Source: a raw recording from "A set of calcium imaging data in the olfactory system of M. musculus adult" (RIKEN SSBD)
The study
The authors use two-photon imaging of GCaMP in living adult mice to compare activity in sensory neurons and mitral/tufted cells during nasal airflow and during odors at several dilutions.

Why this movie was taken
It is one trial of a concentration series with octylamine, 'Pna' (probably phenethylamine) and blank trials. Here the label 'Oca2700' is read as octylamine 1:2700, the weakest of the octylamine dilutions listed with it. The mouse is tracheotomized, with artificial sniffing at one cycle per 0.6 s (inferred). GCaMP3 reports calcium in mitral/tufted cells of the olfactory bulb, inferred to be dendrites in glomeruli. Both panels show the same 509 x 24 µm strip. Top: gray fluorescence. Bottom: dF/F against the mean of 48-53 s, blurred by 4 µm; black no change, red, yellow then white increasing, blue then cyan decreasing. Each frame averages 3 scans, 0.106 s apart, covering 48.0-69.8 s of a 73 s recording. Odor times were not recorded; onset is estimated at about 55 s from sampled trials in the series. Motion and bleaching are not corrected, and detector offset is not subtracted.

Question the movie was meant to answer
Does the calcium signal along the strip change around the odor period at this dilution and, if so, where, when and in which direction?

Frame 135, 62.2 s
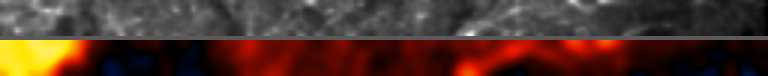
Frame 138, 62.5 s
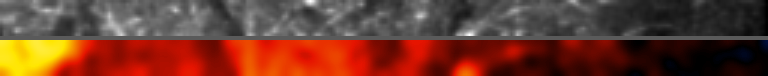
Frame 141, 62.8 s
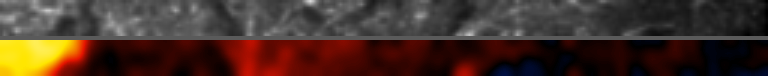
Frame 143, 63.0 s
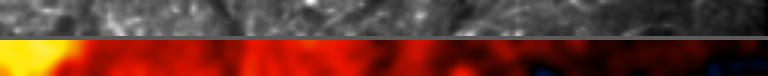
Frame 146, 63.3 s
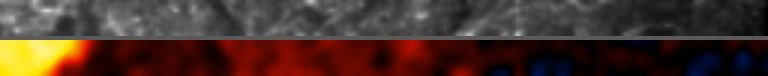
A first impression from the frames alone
The first responder is silent after the presumed offset while its neighbors are excited. Frames: the second-gap territory responds first and most strongly at this weakest dilution, yet by 62.8 s it is near baseline while the end tissue, middle and patch are raised, and it stays near or below baseline to the end. Inference: if lingering octylamine alone kept the neighbors active, the apparently most sensitive territory should be the last to lose its drive. Odor clearance alone is therefore a weak explanation for the late phase. Adaptation or depolarization block of the sensitive axons, inhibition by the newly active neighbors, or a true offset response in the others would fit better.

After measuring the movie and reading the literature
Most sensitive smell unit quiets before its neighbors
In one trial in one mouse, the spot in the smell center that was first to be excited by a weak odor returned to its resting level about a second and a half after the odor seemed to end, while three nearby areas stayed active for several more seconds; the quiet spot looks undriven rather than shut down, but the cause was not tested.

Untested first: there is no odor trace, no receptor-axon signal, no second pulse and one trial per dose, so the cause of D's silence is inferred.

Seen: at octylamine 1:2700 the territory beyond the second gap (D, probably one glomerulus from its size) is excited first, at 55.0 s, and peaks at +1.61. It falls from +0.80 to +0.12 within two sniffs after about 61.8 s. From 63.4 to 68 s it is inside its own pre-odor range in 43/43 frames, while end tissue, patch and middle are above theirs in all 43. Gray and color panels agree, though gray sizes are inflated by display scaling. Smoothing and three-scan averaging can soften timing but not create opposite outcomes in territories tens of microns apart; motion is sub-pixel and the blank drifts slightly down. The reader's 'below baseline' is not supported.

The full contrast holds in 1 of 4 odor trials. In the other three D stays slightly raised (+0.25, +0.17, +0.10). D is excited first in 4 of 4, consistent with highest sensitivity.

Undriven or shut down? D carries a small ripple at the sniff rate. At 1:2700 it is unchanged afterwards (0.036-0.053 and 0.036-0.054). It is lost after 1:300 but not after 1:100, so this test has modest power. More telling, stronger octylamine shrinks D's onset peak (1.61, 1.00, 0.71) and its level during odor (0.96, 0.36, -0.02), with a burst at presumed offset in 2 of 2 higher doses and none at 1:2700. That matches the published failure and rebound of a most-sensitive channel under strong odor (PMC11633753); bulbar inhibition is a published alternative for such dose curves (PMC11908152). Neither is needed for the weak trial. Loss of drive is simplest (about 65%).

Against it: D declines during odor here and in Pna 1:300, so adaptation leaving it blind to residual odor remains open (about 20%). Patch and middle start rising one sniff before D falls, which keeps inhibition of D possible and argues mildly against their release from D.

The reader's inference is half right. Lingering octylamine explains the neighbors' tail poorly, because patch and middle were suppressed, not excited, by this dose; an offset or post-suppression response fits better, a known minority class (PMC3578271). But block, or inhibition of D, is not shown. End tissue is a slow response already rising during odor.

The source paper was not found in the open corpus. A weak second pulse at 63-66 s with axon imaging would decide.

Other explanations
1. Ordinary adaptation leaves D blind to residual octylamine that still drives the neighbors: about 20%. For: D declines during odor in this trial and in Pna 1:300; residual odor was not measured. Against: D still gives +0.80 in the sniff at 61.2 s and then collapses within two sniffs; patch and middle were not net-excited at this dose during odor.
2. Lateral inhibition of D by the newly active neighbors: about 7%. For: patch and middle begin to rise about one sniff before D falls, in gray and color; at 1:100 D's burst coincides with a dip in the middle. Against: D's ripple and resting level are not reduced; end tissue was already above +1.1 while D was above +0.8.
3. Depolarization block of D's axons in the late phase: about 4%. For: block-like loss with an offset burst in 2 of 2 higher octylamine doses. Against: no rebound or undershoot here, ripple kept, weakest dose.
4. Contaminant or carried-over compound driving only the neighbors: about 3%. For: file numbers suggest this trial followed stronger ones. Against: no positive evidence; the blank is flat, but its low file number suggests it came earlier, so it does not test carry-over.
5. Motion, focus, bleaching or display artefact: about 1%. Against: sub-pixel shifts, territory-specific signs, flat to slightly falling blank, agreement of both panels.
For the patch and middle tail alone: offset/post-suppression response about 55%; release from D's inhibition about 20% (against it, the rise starts before D falls); lingering odor about 25%.

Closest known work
Nearest, PMC11633753 (passages opened), Sci Adv 2024: the most sensitive glomerulus gives, with strong odor, a smaller peak, a drop below baseline and a rebound after the stimulus, attributed to receptor-neuron depolarization block rather than bulb circuits. Same: D's dose series and offset bursts at 1:300 and 1:100. Different: ethyl tiglate, 60-s stimuli for the rebound; here amines, about 6 s of odor, artificial sniffing. Left as new: only the weak-trial contrast, D at rest while suppressed neighbors become excited after presumed offset.
PMC11908152 (passages opened), preprint 2025: nearly half of mitral/tufted glomeruli rise then fall with concentration, the most sensitive more so, explained by intra- and interglomerular inhibition. Same: D non-monotonic; middle suppressed at weak and excited at strong dose. Different: mechanism; passages read do not treat the post-odor phase.
PMC3578271 (passages opened): OFF responses in 2% of glomerular regions and 3% of juxtaglomerular cells. Same: offset excitation. Different: no sensitivity ranking.
PMC6397952 (passages opened): some mitral/tufted cells signal concentration decrements; spikes, not glomeruli.
PMC6056506 (passages opened): TAAR glomeruli are the most sensitive amine receptors in the dorsal bulb; D's receptor is unknown.
PMC8474650 (abstract opening only): bulbar contribution to adaptation.

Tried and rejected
D below baseline late: rejected, 43/43 frames in its pre-odor range. Loss of sniff ripple as a sign of block: not seen at 1:2700; lost at 1:300; not lost at 1:100. Offset rebound in D at 1:2700: none. My first statement that the pattern repeats in 3 of 3 other odor movies was too wide: D returns fully to range in none of them. Late sniff phase in the middle as a test of lingering odor: dropped, phase depends on exact sniff frequency (estimates 1.647-1.675 Hz). Washout speed from the later rebound at 1:100: dropped, onset is also 0.6-0.8 s later there. Absolute brightness across trials: not used, display scaling may differ.

